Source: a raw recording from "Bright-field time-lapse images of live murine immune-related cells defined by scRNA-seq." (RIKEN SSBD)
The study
Single live mouse cells were filmed without labels, then isolated by an automated cell picker and profiled by single-cell RNA sequencing, which gave each cell its type. One set covers three cell lines (T cell, leukemia, hematopoietic progenitor); the other covers primary peripheral blood mononuclear cells (CD4+ T, CD8+ T and B cells).

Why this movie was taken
It is one of many recordings pairing a cell's bright-field appearance over time with its sequencing-defined type; it was not chosen for a particular event. It shows one primary blood CD4+ T cell. No treatment, stimulus or control is recorded; mouse strain, medium, temperature and substrate are not given. Greyscale transmitted light, Nikon Ti2-E inverted microscope, 20x objective, one focal plane. Brightness is optical contrast and depends on focus, not a reporter. 30 frames, 1 min apart, 0 to 29 min; single panel, 32 x 32 µm field. The 100 x 100 px originals were enlarged 4x (bicubic; 0.08 µm per pixel as shown), so fine detail is limited; contrast is fixed, and no frames were dropped or averaged. The crop appears re-centred on the cell in each frame (inferred), so travel across the dish cannot be read. Any other cell in view is of unknown type.

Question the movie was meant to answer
What do the outline, size, internal texture and optical contrast of this cell look like over 29 min, and do they change?

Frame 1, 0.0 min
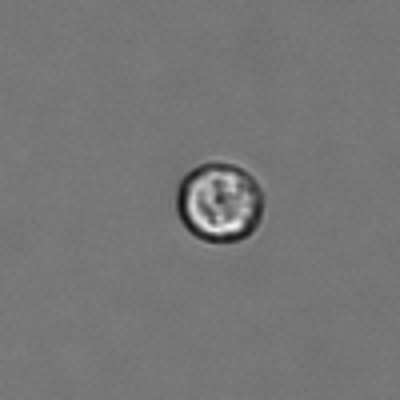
This CD4+ T cell is a small circulating lymphocyte, a helper cell that in the body crawls through lymphoid tissue scanning antigen-presenting cells with its T-cell receptor. In resting lymphocytes generally, a compact nucleus fills most of the volume, leaving a thin rim of cytoplasm with a few mitochondria. Beneath the membrane, a contractile actin cortex keeps the unattached cell round; when chemokine, adhesion or receptor signals polarise that cortex, the cell extends a leading edge and a trailing uropod. With no stimulus recorded, the movie asks how stable this one cell's shape and texture are over half an hour, before sequencing assigned its identity.

At the start the cell is rounded and unpolarised, with no lamellipodium, uropod or bleb. It measures roughly 7 µm across, which fits a resting cell rather than an enlarged blast, though size alone cannot prove quiescence. It is about 10% longer than wide, but perhaps half of that is optical, since other round CD4+ T cells in this dataset look about 5% longer along much the same axis. Its smooth, continuous outline suggests an intact membrane under fairly even cortical tension. The mottled interior probably reflects clumped chromatin, with organelles overlying it, but without a label I cannot assign any dark patch to a nucleolus or a mitochondrion. One flank is slightly flattened and fainter. Other round T cells here are also fainter toward much the same side, so uneven illumination explains this better than a weak patch of cortex. No other cell is in contact with it.

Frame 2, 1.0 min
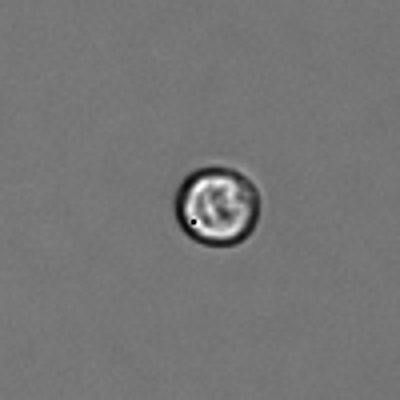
The T cell stays rounded and about the same size, so its cortex is still holding a fairly even tension, with no protrusion or bleb to suggest that it is polarising. It is nevertheless travelling: a faint fixed pattern in the background slips past it by about 10 µm in this minute. A round cell with no front or tail is not crawling in the usual way, so it is probably being carried over the dish by slow fluid movement, although drift of the stage could look the same.

The dark central patches have shifted and the pale band inside the rim is more continuous, yet part of the interior pattern carries over. The cell therefore need not have turned far, and organelle movement, a small turn of the nucleus or a slight focus change could each account for the difference; the slightly heavier rim makes focus a real contender. A mottled notch now cuts into the pale band on the fainter flank. It could be an organelle or part of the nuclear edge, but that flank is also the paler side in other round T cells of this dataset, so its faintness is not evidence of a lasting structure. The new pinpoint black dot is far sharper than any cell detail here, so it is probably a pixel artefact, not a granule.

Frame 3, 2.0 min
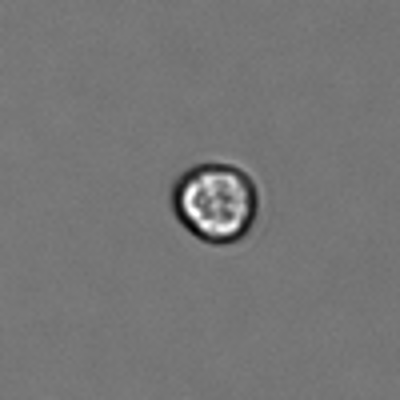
The T cell's cortex is no longer evenly round: the side opposite the old notch has straightened into a short flat facet, giving the outline a slightly angular shape at an unchanged size of about 7 µm. This could be a local change in cortical actomyosin tension, or a passive turn presenting a different profile of a not quite spherical cell. With no protrusion, bleb or tail, it is not polarisation, and one frame cannot show whether the facet will last.

The notch has gone and the rim there is darker and more continuous, so it was either a transient detail or one that turned out of view. The interior now shows several separate dark patches around a paler centre and keeps almost nothing of the previous arrangement. The cell has drifted another 8 µm or so against the background, and a cell carried over a surface can turn as it goes, so rotation is a strong contender alongside organelle movement and a focus shift. The black dot has vanished, consistent with an artefact.

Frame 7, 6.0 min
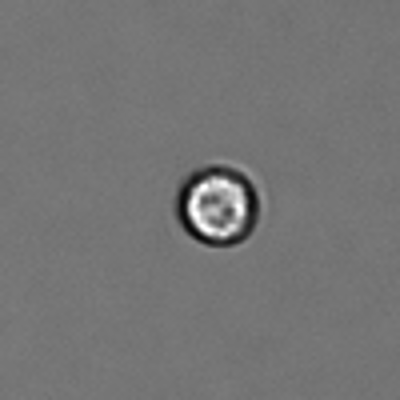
The T cell has returned to a nearly round outline at about the same size, so the flat facet did not become a lasting asymmetry. It was gone within a minute. Slight angularity returned on other flanks at 4 and 5 min, then largely smoothed out. No flank keeps extending, so these are small fluctuations rather than polarisation. Either weak, shifting cortical actomyosin tension or rolling of a slightly uneven cell could produce them.

The cell keeps drifting at roughly 7 to 11 µm each minute in one general direction. Travelling that far by rolling without slipping would turn a cell this size by more than 100 degrees a minute, and thermal motion alone could turn a free sphere this small by tens of degrees. The interior does not behave like a steady wheel: the dark patches rearrange in most minutes, but from 4 to 5 min much of the pattern carries over despite about 7 µm of travel. The cell therefore probably slides or floats for part of the time and turns irregularly, and the nucleus need not be remodelling its chromatin. By 6 min the rim is heavier and the pale band inside it more continuous, which probably reflects focus rather than a thicker cortex, since the cell has not visibly shrunk or swollen.

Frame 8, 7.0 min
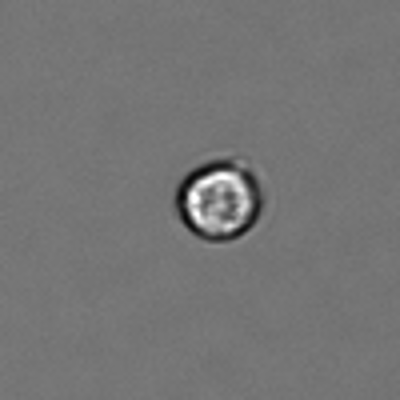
The T cell now carries its first distinct surface feature, a small pale bump about 1 µm across with a faint dark edge, sitting just outside the rim. The dark rim thins where they meet, and the neighbouring flank has straightened. One possibility is a small bleb, where cytoplasm pushes the membrane outward after local detachment from, or weakening of, the actin cortex. A short actin-driven ruffle, or a vesicle or particle stuck to the surface, would look similar, and any of these could simply have rolled into view. If it is a bleb, it should round up and then retract over the next minute or two; an attached particle should persist and travel with the cell.

The cell body keeps its size and has no tail, so this is not polarisation. The interior patches have rearranged again and are less sharply separated, while the rim is slightly thinner, so rotation and focus both remain plausible.

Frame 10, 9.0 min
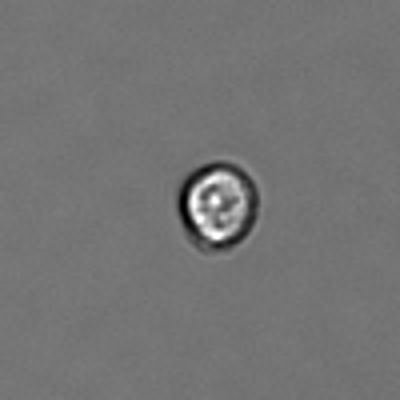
The T cell has lost one surface feature and gained another on nearly the opposite side. The small bump was gone by 8 min, though the pale band inside the rim was broken near its former site. Such a short life fits a retracting bleb or a collapsing ruffle, but a particle rolled out of view is not excluded.

By 9 min a low, faint grey cap lies outside the dark rim, about 2 µm wide and well under 1 µm high. Its weak contrast suggests thin, organelle-poor cytoplasm, as in a shallow bleb or a small actin-driven protrusion. It could also be the earlier feature carried round by rolling, though it is broader.

The body has become slightly oval, lengthening toward the capped end and narrowing across it, so some active shape change is now more plausible. If the cell is polarising, the cap should persist and enlarge. The dark patches now surround a bright spot, which could be internal rearrangement or just rotation or focus.

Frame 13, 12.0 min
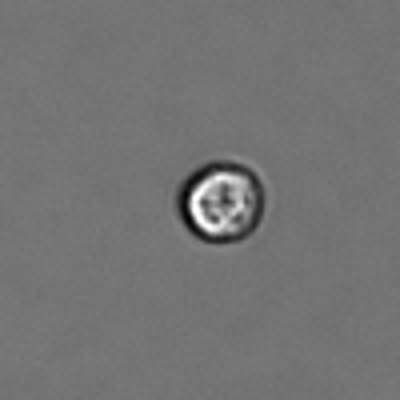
The T cell did not polarise: the cap was gone by 10 min, and the body is nearly round again at about 7 µm, so the slight elongation at 9 min was not the start of a leading edge. A bright interior spot stayed in almost the same place from 9 to 10 min while the cap vanished. If that spot is a real structure, the cell rolled little, which favours retraction of a shallow bleb or protrusion. A central bright spot can also come from the cell acting as a lens, so this is only modest support.

The outline then changed elsewhere, with one flank straight at 10 min and another forming a flat facet with blunt corners at 11 min, both largely smoothed by 12 min. Such brief, shifting deformations probably reflect local cortical actomyosin fluctuations, although rolling could contribute. The pale band remains broken near the 11 min facet, where a small dark patch now lies close to the rim, possibly an organelle or part of the nuclear edge.

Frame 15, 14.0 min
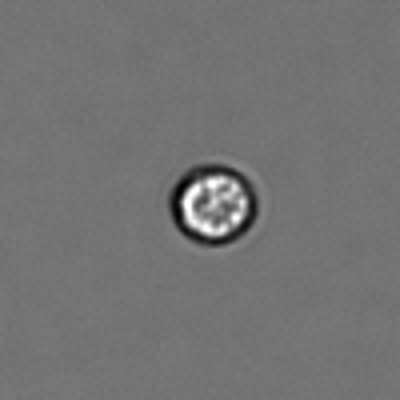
The T cell spends this interval quiet at its surface: it stays close to round at about 7 µm, at most 7 to 9% longer than wide, with no bump, cap or tail. Its outline changes less from minute to minute than in most of the record so far, so the cortex has settled back to fairly even tension after the facets at 10 and 11 min. The break in the pale band has largely closed and the small dark patch near the rim there is gone. That patch was therefore not a fixed feature of the view, and may have moved inward or turned out of focus.

Inside, the dark material briefly forms two lobes split by a pale band at 13 min, then a broken ring around a paler centre by 14 min. The cleft could be an indented nucleus seen from one side, but it lasted a single frame, and with no furrow it is not division. A bright spot near the rim stays in almost the same place from 13 to 14 min while the lobes rearrange, even though the cell drifts about 10 µm in that minute. If it is one structure, the cell was carried along with little rolling, leaving internal movement or focus as contenders.

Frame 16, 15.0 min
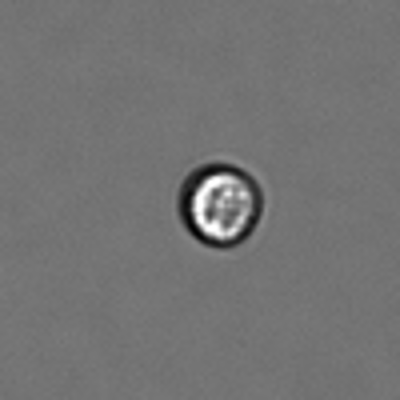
The T cell keeps a smooth, nearly circular outline at about 7 µm, so the cortex still holds even tension, but its optical interior looks lopsided. The pale zone has narrowed to an oval set off-centre, and the dark rim is broader and softer along two opposite flanks, most clearly on one. Because the outer edge did not bulge or lengthen, this is not polarisation or swelling. The heavier flank is the side on which the rim has been darker in most earlier frames, and other round CD4+ T cells in this dataset are darker on much the same side. Uneven illumination, exaggerated by a small change of focus or height, is therefore the simplest cause. An off-centre nucleus with more cytoplasm on one side could add to it, but this frame does not show one.

The bright spot that held its place near the rim from 13 to 14 min is gone, and two others now lie on a different part of that side. The modest rolling I inferred for that earlier minute therefore need not apply here, and with another 10 µm or so of drift rolling is again a strong contender. The dark patches have regrouped with no furrow or lasting cleft.

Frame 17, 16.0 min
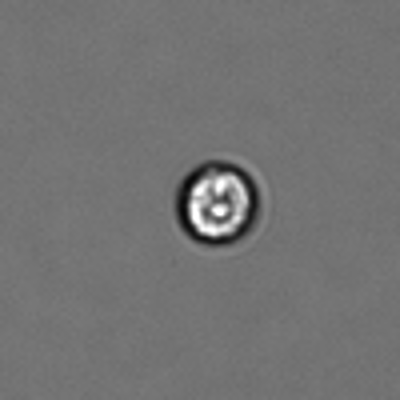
The T cell has lost its lopsided look within a minute: the dark rim is again fairly even in width, and the body is still about 7 µm across, at most very slightly oval. The off-centre pale zone at 15 min was therefore not the start of a lasting redistribution of nucleus and cytoplasm. Its quick reversal suits rolling or a small shift in depth better than polarisation, and no bump, cap or tail has appeared.

A small grey notch now cuts into the inner side of the rim, while the outer edge stays continuous. A bright wedge next to it points inward, splitting the upper dark material. This could be an organelle or a nuclear indentation near the surface, perhaps the notch seen at 1 min rolled back into view, but nothing links the two. The dark patches now partly encircle a bright central spot, as they did around 9 min. The stronger outer halo suggests a focus change, so that spot may be lensing by the cell rather than a structure.

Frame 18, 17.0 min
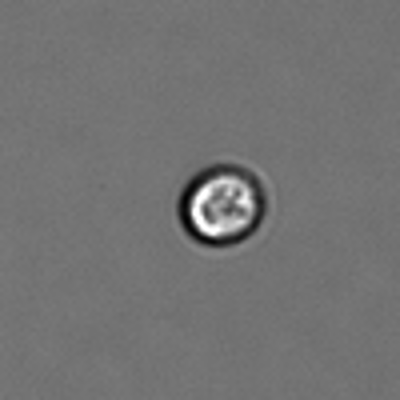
The T cell is lopsided again after one even minute, with a broader, greyer rim along one flank and the pale zone shifted off-centre, as a passing local change rather than a polarising one. The overall contrast again follows the usual pattern, heaviest on the side where this cell and other round CD4+ T cells in the dataset are usually darker, so the returning imbalance is probably mostly illumination and focus rather than an off-centre nucleus. The grey flank itself could be a brief cortical bulge in depth or a slight tilt of the cell, and one focal plane cannot separate these.

The body is slightly oval, almost 10% longer than wide, with one flank a little straighter, but still about 7 µm across. Nothing projects beyond the rim, so this remains within its earlier shape fluctuations and is not polarisation.

The notch, wedge and central bright spot have all gone, leaving separate dark patches in a greyer interior. Losing them together fits rotation, or lensing in the spot's case, better than several organelles moving independently, and the cell has drifted about 8 µm in the same minute.

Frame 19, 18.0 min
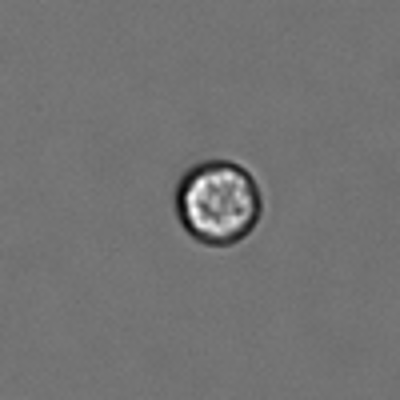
The T cell has evened out again: the broad grey flank is gone, the rim is thinner and more uniform, and the pale zone is wider and better centred. The body is still about 7 µm across and nearly round, so the widened interior does not mean swelling. A trace of the usual heavier side remains, as expected if illumination sets it. The swings between lopsided and even views since 15 min then need only small changes in focus, cell height or tilt, and do not require an off-centre nucleus turning in and out of view.

The interior looks finer and flatter in contrast, with the pale band broken into small beads. Such a global change points to focus as well as any turning, rather than sudden chromatin or organelle remodelling. One elongated dark patch lies close to its earlier place, and more of the interior pattern carries over than in most minutes although the cell drifts about 8 µm. That favours being carried along with little rotation in this minute.

One flank is slightly straighter, but nothing projects beyond the rim and the cell remains unpolarised.

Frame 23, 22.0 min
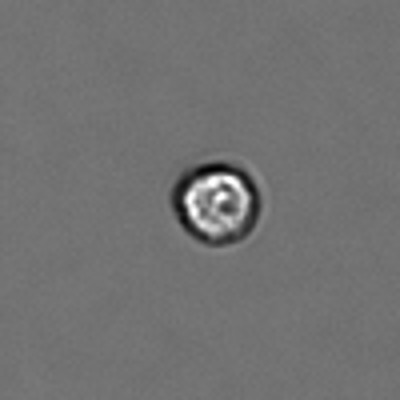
The T cell body makes its largest elongation so far, then partly reverses it. It is still round at 19 min, with a new break in the pale band along one flank. By 20 min it has lengthened toward that flank into a blunt oval, about 13 to 16% longer than wide. At 21 min it is still oval, 10 to 13% longer than wide, with a broad grey margin at that end.

The two oval frames share one end, so a weak local bulge, where the cortex yields or actin pushes outward, is plausible, though a tilting, uneven cell could mimic it. The case is weaker than it looks, because this flank is the side on which round CD4+ T cells in the dataset are generally paler, and they tend to look about 5% longer along this axis. Only the excess over that, and the greying beyond the usual, need come from the cell.

By 22 min the body is rounder but angular, with a softer, broader margin and a blunt corner on nearly the opposite side. The cell did not hold one axis, so this is not stable polarisation. It keeps drifting throughout, by 5 to 9 µm each minute, with no front or tail to drive it. The bright spot seen at 21 and 22 min changes form and place, and may again be lensing.

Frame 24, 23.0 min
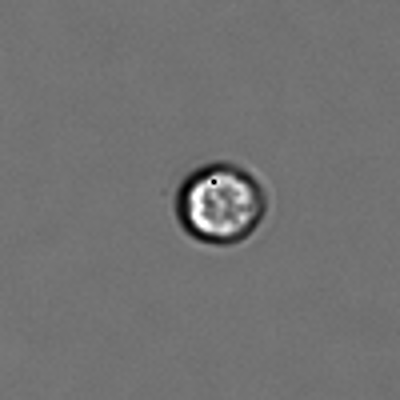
The T cell deforms again, drawing one flank out into a low, blunt corner and becoming slightly oval, about 10% longer than wide, while keeping its overall size of about 7 µm. The rim at the corner is thinner and greyer, and the pale band inside it is interrupted by a dark patch reaching toward the edge. A small local bulge could do this, where the cortex yields or actin pushes outward and the cytoplasm behind it shifts. A tilted, uneven cell could give the same profile. The corner does not project as a distinct bleb or lamellipodium, and with no tail opposite, this is not established polarisation.

The soft, broad margin seen at 22 min has become compact and dark, so it too was short-lived. The bright central spot has gone and the interior is now a finer mottle, again favouring turning or lensing over a lasting structure. The pinpoint black dot resembles the one at 1 min and is probably another pixel artefact.

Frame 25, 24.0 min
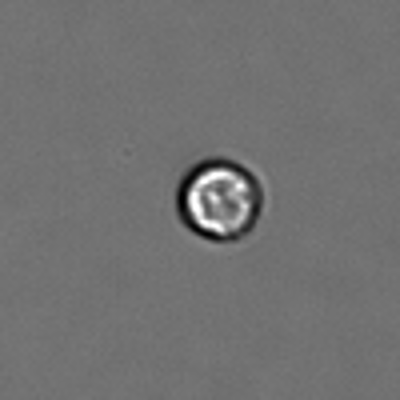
The T cell has pulled its blunt corner back in within a minute and is nearly round again at about 7 µm, so the cortex has recovered a more even tension and the corner was not an early leading edge. The recovery looks incomplete. The rim on that flank is still thin and grey, and a dark notch still breaks the pale band there, close to its place at 23 min. The outline just beside it is slightly uneven.

A small bulge being drawn back by cortical actomyosin fits this; in other cell types, blebs are withdrawn over 1 to 2 min [PMC4632591]. A turn of an uneven cell could do the same. The lingering grey rim cannot decide between them, because that flank is the usually paler side in round T cells of this dataset, and the rest of the interior has kept none of its earlier arrangement. The cell drifts more slowly here, about 4 µm in the minute, so there is less travel to drive rolling.

The fine mottle has become coarser patches around an off-centre bright spot, and the pale band is thicker on the opposite side. Slight tilt or focus could explain this without chromatin remodelling. The black dot has vanished, as expected of an artefact.

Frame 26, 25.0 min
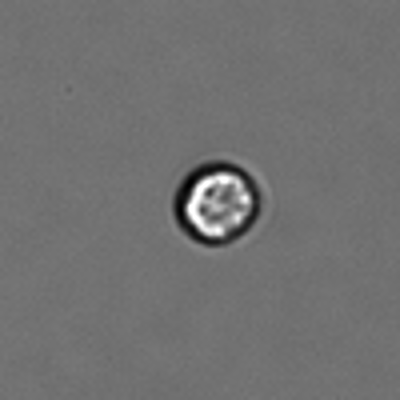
The T cell finishes recovering from its blunt corner: the thin, grey rim on that flank is dark and continuous again, and the uneven outline beside it is smooth. The cortex has probably returned to near-even tension about two minutes after the corner appeared, as expected of a small bulge drawn back by actomyosin. However, the rim is heavier and the outer halo stronger around much of the cell, so a focus shift may have helped hide any remaining thin margin. At about 7 µm, with only slight flattening of two flanks and nothing projecting, the cell remains unpolarised.

The notch on that flank has shrunk to a small grey gap between bright beads. On the opposite side, two compact dark spots now stand out near the pale band, and the off-centre bright spot has gone. The spots could be organelles or dense chromatin brought into focus or turned into view; one frame cannot show that they are new.

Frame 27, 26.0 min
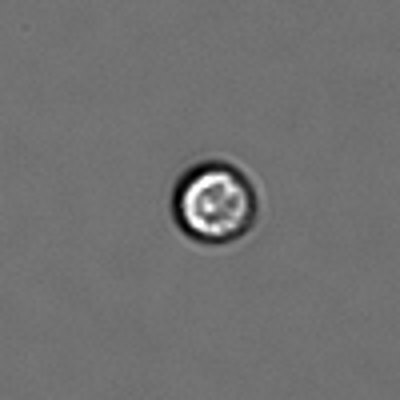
The T cell rounds up slightly further, losing the slight flattening seen at 25 min, so its cortex now holds nearly even tension at an unchanged width of about 7 µm. Nothing projects from the surface and the cell remains unpolarised. The rim on the former corner's flank is again somewhat greyer than elsewhere, but the outline there has not bulged. As that flank is the usually paler side in round T cells of this dataset, the greyness is better read as illumination, focus or tilt than as a cortex yielding again.

The grey gap in the pale band there has closed, and a rounded dark patch now lies just inside it. This could be the same organelle or nuclear edge shifted inward, or a different structure turned into view. The two compact dark spots on the opposite side have gone and a bright off-centre spot lies near their former place, so they were not lasting features of this view. The outer halo is a little weaker than at 25 min, so focus or cell height has probably shifted again, and the bright spot may be lensing rather than chromatin or organelle remodelling.

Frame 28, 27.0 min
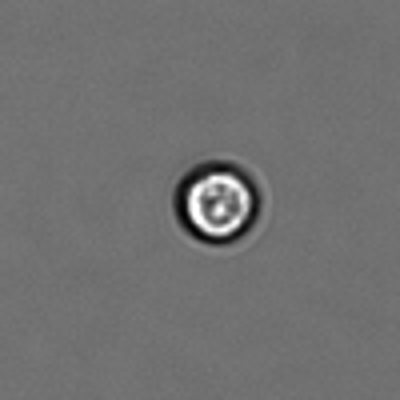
The T cell stays nearly round at about 7 µm, with no bump, cap or tail, so its cortex is still under fairly even tension and the cell remains unpolarised. The former corner's flank has not bulged again, and its rim is dark and continuous. The greyness at 26 min therefore looks like a passing optical or tilt effect rather than a lasting weak patch of cortex. Roughly opposite, the rim is broader over a slightly straighter flank. This is within the earlier fluctuations and could be slight cortical flattening or a small tilt.

The beaded pale band has joined into a smoother, nearly complete ring around a smaller mottled interior. Since the cell has not shrunk, a focus or height change is more likely than nuclear condensation. The rounded dark patch near the former corner has spread into a fainter area, while the bright spot lies about 0.7 µm from its old place. A modest turn, organelle movement or shifting lensing could explain both.

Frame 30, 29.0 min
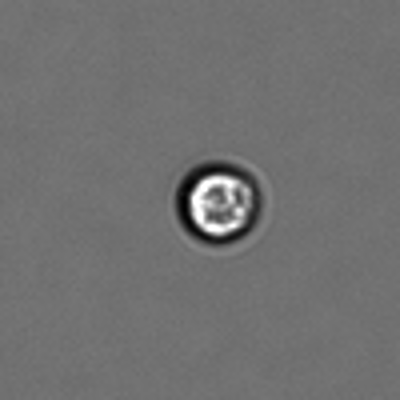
The T cell makes one more brief deformation before the recording ends. At 28 min it draws out a low, blunt corner with a straightened flank beside it, and a bright bead interrupts the pale band behind the tip. By 29 min the corner has mostly rounded off, leaving a greyer rim and an elongated dark patch just inside. A small cortical bulge pulled back by actomyosin fits, though a turning, uneven cell could look similar. The corner lies on roughly the same side as the one at 23 min, but that is also the side on which round T cells in this dataset look paler, so the match is not good evidence of a weak patch of cortex.

Much of the interior pattern carries over from 27 to 28 min while the cell drifts about 8 µm, so it was carried along with little turning in that minute. The dark material has then regrouped by 29 min without a furrow. Over 29 min the cell stayed about 7 µm across and never held an axis, front or tail, yet it moved about 215 µm against the background in an almost straight line. That suits an unpolarised, probably resting lymphocyte carried passively and showing small shape fluctuations, but appearance alone cannot prove quiescence.

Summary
This CD4+ T cell kept one rounded, unpolarised state for 29 min while its outline fluctuated on a scale of a minute or two. A contractile actin cortex generally keeps unattached lymphocytes round; a sustained local imbalance would produce a leading edge and uropod, and neither formed here. The cell nevertheless drifted about 7.5 µm each minute against a fixed background pattern, some 215 µm in an almost straight line, probably carried by fluid. The body stayed about 7 µm across, and each deformation was temporary: a flat facet at 2 min, a small bump at 7 min, a faint cap with elongation at 9 min (gone by 10 min), a facet at 11 min, a blunt oval at 20 to 21 min, and low corners at 23 and 28 min, each largely rounded off a minute later. Weak cortical yielding followed by actomyosin recovery would explain these, but rolling or tilting of an uneven cell could contribute. Between them the cell was quieter, as at 13 to 14 min. The internal patches regrouped in most minutes without a furrow or lasting cleft, probably through turning, organelle movement and focus shifts combined.

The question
The movie answers this partly. Outline and size are clear: the cell is nearly round and about 7 µm wide at 3, 16, 24 and 29 min and slightly oval at 0 min, with brief departures, best seen at 7, 9, 20 to 21, 23 and 28 min, and no clear net growth, shrinkage or polarisation. Internal texture is mottled and changes throughout (compare 0, 9, 16 and 29 min), though part of the pattern sometimes lasts a minute (0 to 1, 4 to 5, 9 to 10, 27 to 28 min); its parts cannot be identified. Optical contrast also changes: the rim and outer halo are heavier at 16 and 29 min than at 0 min, and interior contrast rises over the record, which a slow focus or height change would explain. The rim is darker on one side in most frames, but other round CD4+ T cells in the dataset share this, so it is mainly illumination. One focal plane cannot separate focus from cell height or turning. The single cell shows neither what is typical of CD4+ T cells nor what distinguishes them.

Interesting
First, the cell repeatedly deforms for only a minute or two, close to the 1 to 2 min over which blebs are withdrawn in other cell types [PMC4632591]. This could be low-level blebbing or actin ruffling in an otherwise unpolarised cell. A second CD4+ T cell from the same plate fluctuated about as much while almost stationary as while moving, so drift is not needed. I am moderately sure some of it is active. Imaging every few seconds with membrane and actin reporters, with and without myosin II or Arp2/3 inhibition, would test it.

Second, the cell travels at a speed a crawling T cell could reach, but without polarity. A round B cell and other T cells in the dataset also moved in broadly this direction, which favours fluid flow or stage drift over motility; the second CD4+ cell's long pauses, perhaps by sticking to the dish, argue against steady stage drift alone. Confidence in passive transport is fairly high. Inert beads beside the cells and a mark on the dish would test it.

Third, the interior rearranges while size stays constant. Rolling during drift, nuclear turning or organelle traffic could do this. Some pattern survives several drifts of 7 to 10 µm, so the cell does not roll steadily like a wheel, and the slower CD4+ cell rearranged too. A mixture of irregular rotation, focus and internal movement seems likeliest, with low to moderate confidence. Nuclear and mitochondrial dyes with a surface-bound bead and z-stacks would separate them.

